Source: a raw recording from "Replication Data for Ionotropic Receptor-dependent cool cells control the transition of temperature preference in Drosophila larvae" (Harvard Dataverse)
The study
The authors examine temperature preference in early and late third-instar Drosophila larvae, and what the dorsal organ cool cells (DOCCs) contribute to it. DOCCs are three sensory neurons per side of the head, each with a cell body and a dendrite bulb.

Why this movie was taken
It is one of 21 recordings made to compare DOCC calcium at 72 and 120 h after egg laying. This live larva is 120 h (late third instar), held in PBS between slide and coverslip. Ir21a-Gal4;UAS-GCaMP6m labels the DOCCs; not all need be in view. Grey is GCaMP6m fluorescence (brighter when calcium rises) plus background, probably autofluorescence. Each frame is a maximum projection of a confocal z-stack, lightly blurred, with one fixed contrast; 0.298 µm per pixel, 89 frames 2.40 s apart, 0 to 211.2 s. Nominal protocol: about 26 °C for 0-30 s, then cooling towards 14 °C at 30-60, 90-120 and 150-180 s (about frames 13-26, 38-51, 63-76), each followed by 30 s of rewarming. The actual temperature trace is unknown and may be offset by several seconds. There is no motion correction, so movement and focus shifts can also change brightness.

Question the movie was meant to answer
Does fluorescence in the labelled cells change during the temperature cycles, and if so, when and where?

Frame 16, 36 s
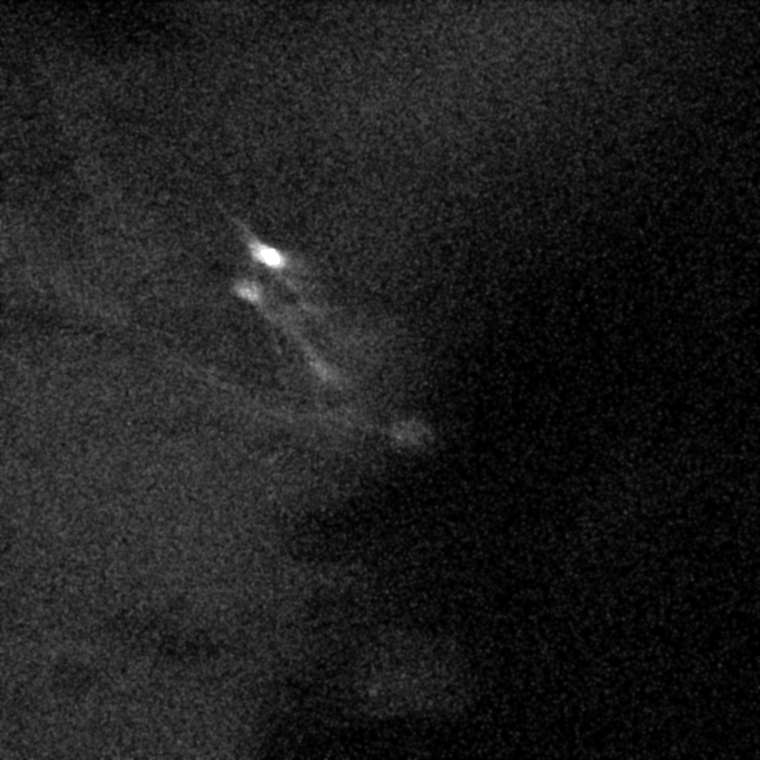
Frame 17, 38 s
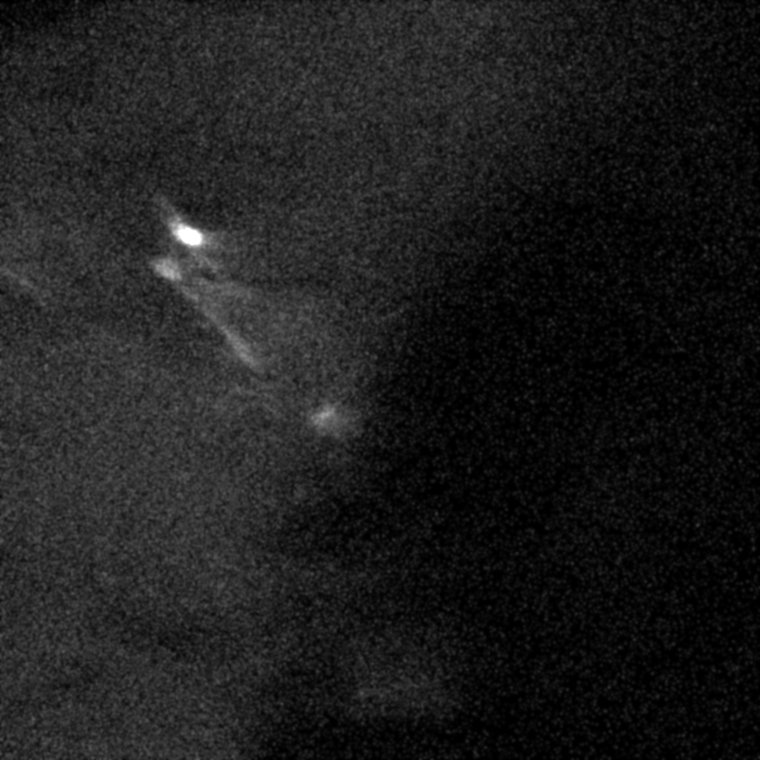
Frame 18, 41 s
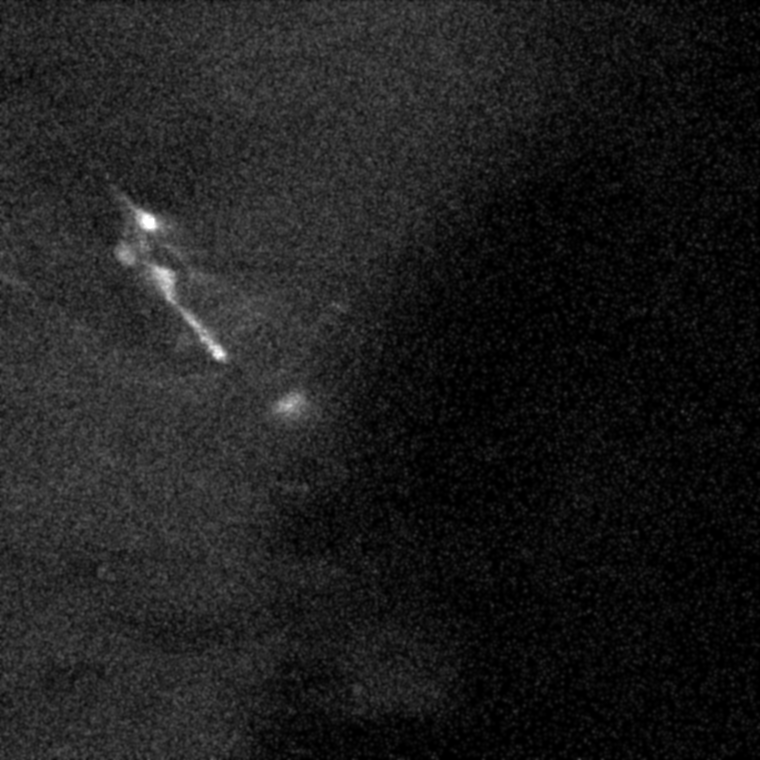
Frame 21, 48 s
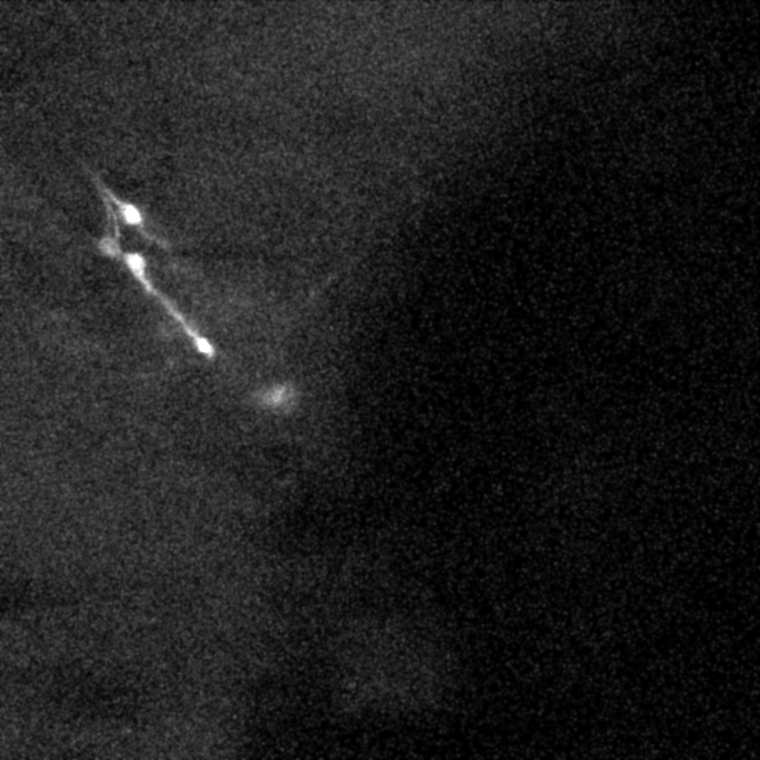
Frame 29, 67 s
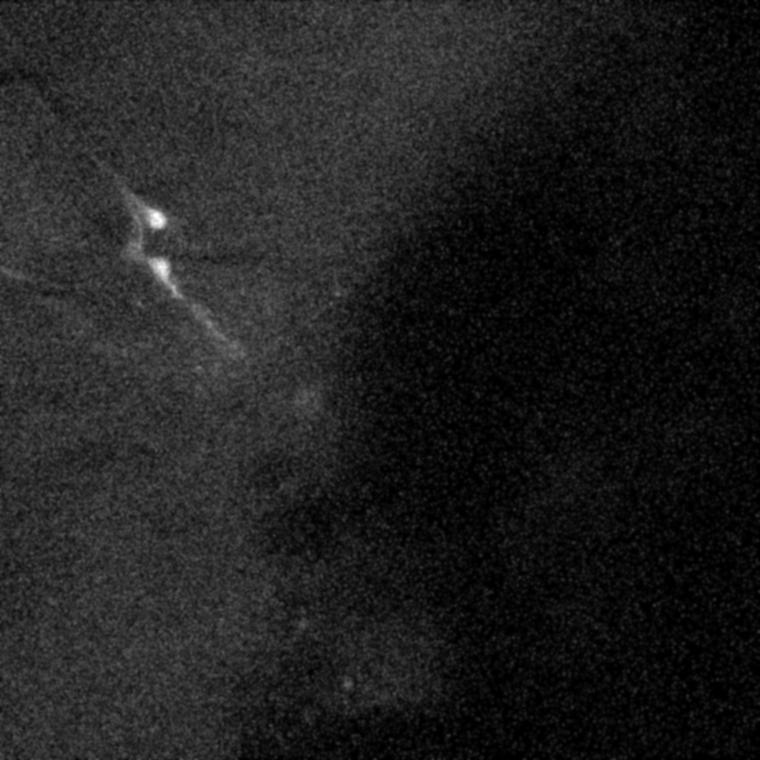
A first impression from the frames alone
The calcium response narrows from both ends over three nominally identical cycles. Seen: the first cell stays above half-maximum for about 43, 31 and 24 s. Onset comes about 0, 8 and 12 s after nominal cooling, and the fall comes progressively earlier after rewarming. Background steps near every nominal switch argue against a drifting schedule, and a simple delay would not also advance the fall. Inference: incomplete cooling, overshooting rewarming, adaptation or a shifting activation temperature could each do this. A growing onset delay in three other recordings of the protocol, noted earlier, makes a peculiarity of this larva unlikely.

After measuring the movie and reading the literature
Cool-cell responses shorten over three cooling cycles
In all five fly larvae that could be timed, cool-sensing neurons responded for a shorter time in each of three cooling cycles meant to be identical; whether the stage ran warmer each time or the cells adapted could not be tested, because no temperature trace is available.

The test that would name the cause, fluorescence against measured temperature, cannot be run here, since no temperature trace was found. What follows separates what is seen from what is guessed.

Seen: dorsal organ cool cells raise calcium when a larva is cooled, and over three nominally identical cycles the response shortens. In this larva the brightest cell is on for 41.9, 29.2 and 23.0 s, starting -0.2, 9.0 and 12.8 s after nominal cooling and falling 11.6, 8.2 and 5.8 s after nominal rewarming. It is clipped, but its unclipped neighbour also shortens, to 32.9, 27.4 and 23.2 s. Across 10 traces from five larvae, both the later onset and the shorter response appear at both steps in 10 of 10 at a half-height level; at a lower level the strict width count drops to 6 or 7. The earlier fall is weaker: 8 of 10, and one 72 h larva lacks it clearly. A sixth larva could not be timed. So 'narrows from both ends' holds for four of five larvae, 'starts later and lasts less' for all five.

Could the recording make it? These are maximum projections without motion correction, at one clipped contrast. Movement clouds the late cell's first onset. But two brightness measures agree at half height, unclipped peaks in the neighbour largely hold, and the cells lag the background switch by 8-13 s in later cycles. Some traces in other movies do lose peak height, which could exaggerate narrowing there. The switches keep time in four 120 h movies; at 72 h this is unverified.

Guessed: the cooler was a thermoelectric module fed by a 2 A supply, with no feedback mentioned, and the same laboratory later described starting at room temperature and rewarming to 26-28 C. A stage running warmer each cycle would delay onset, advance the fall and lower resting brightness. Such a model brings timing error from 3.97 to 1.49 s. I give this about 60%.

The evidence does not exclude adaptation. A model with identical cycles and a set point adapting over about 49 s fits equally well with one fewer parameter. The paper's steady response in a one-minute cold hold does not rule it out: in the fitted model six of seven early cells stay on for at least 51 s. Both models mishandle the late cell.

The first reader rightly listed several causes and rightly doubted a peculiarity of this larva. The nearest paper opened, PMC9701816, times only the first cycle; what is left as new is the cycle-by-cycle shortening, not its cause. Practical advice: do not pool cycles, and plot against temperature.

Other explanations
1. Cellular adaptation (shifting set point or recovery from warming inhibition) under identical cycles, about 30%, possibly combined with drift. For: rmse 1.49 s, two shared parameters against three, time constant about 49 s; explains the resting drop and A falling before C. Against: weak. The paper says 72 h responses 'only subtly declined' over 60 s of cold. I ran the fitted model through such a hold: the drive falls from -8.85 to -2.59, but 6 of 7 fitted early cells stay on for at least 51 s and B for 31 s, so a saturated indicator could still look steady. This observation does not exclude adaptation. C is fitted badly by this model too.
2. Room-temperature start plus equal later cycles, under 10% alone: may explain cycle 1 to 2, not the further delay in 10 of 10 traces in cycle 3.
3. Slipping schedule, under 5%: switches stay within about 2 s in 4 movies at 120 h; unverified at 72 h. A delay would not advance the fall.
4. Bleaching, focus, movement, projection or clipping as main cause, under 5%: unclipped B peaks largely hold, cells respond 8-13 s after the background step in cycles 2-3, two brightness measures agree at 50%. other3, other4 upper and other5 right peaks do decline; fixed levels could then exaggerate narrowing there.
5. Late-larval receptor loss, under 2%: both 72 h movies show the onset delay.

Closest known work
Nearest: PMC9701816 (opened by search terms). Same: laboratory, cells, cooler, three cycles, times to 50% of maximum. Differs: its stated timings are for the first cycle only. Left as new: the cycle-by-cycle shortening as a measured fact; no mechanism.
PMC11459462 (opened in part): A-type cells typically respond faster than B-type and together, resembling the early pair and late cell here; no narrowing in passages read.
PMC4851551 (opened by search terms): DOCC calcium follows a 14-20 C sinusoid; no narrowing in passages read.
PMC10641456 (opened by search terms): only references matched; uninformative.
PMC8055001 (opened): source. Budelli 2019, Klein 2015 and Hernandez-Nunez 2021 on phasic or A/B-type cells were cited in these papers but not opened; they may bear on adaptation.

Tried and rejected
Other2 timings (too dim). other3 own-half timings (cycle 2 rest contaminated by slow decay; rest before cycle 3 used). Background as thermometer: it marks switches only; in 72 h movies even that fails (other5 one corner has the right sign at all six switches, chosen after the fact; other6 corners disagree). Identical cycles with fixed thresholds (rmse 3.97 s). One drifting or adapting model for A and C together fits C's onsets badly. Fitting A alone uses 5 parameters for 6 times: sufficiency only. Frames 28-29 of other4 interpolated because the picture was lost. My earlier use of the paper's 60 s hold as evidence against adaptation is withdrawn after a check.

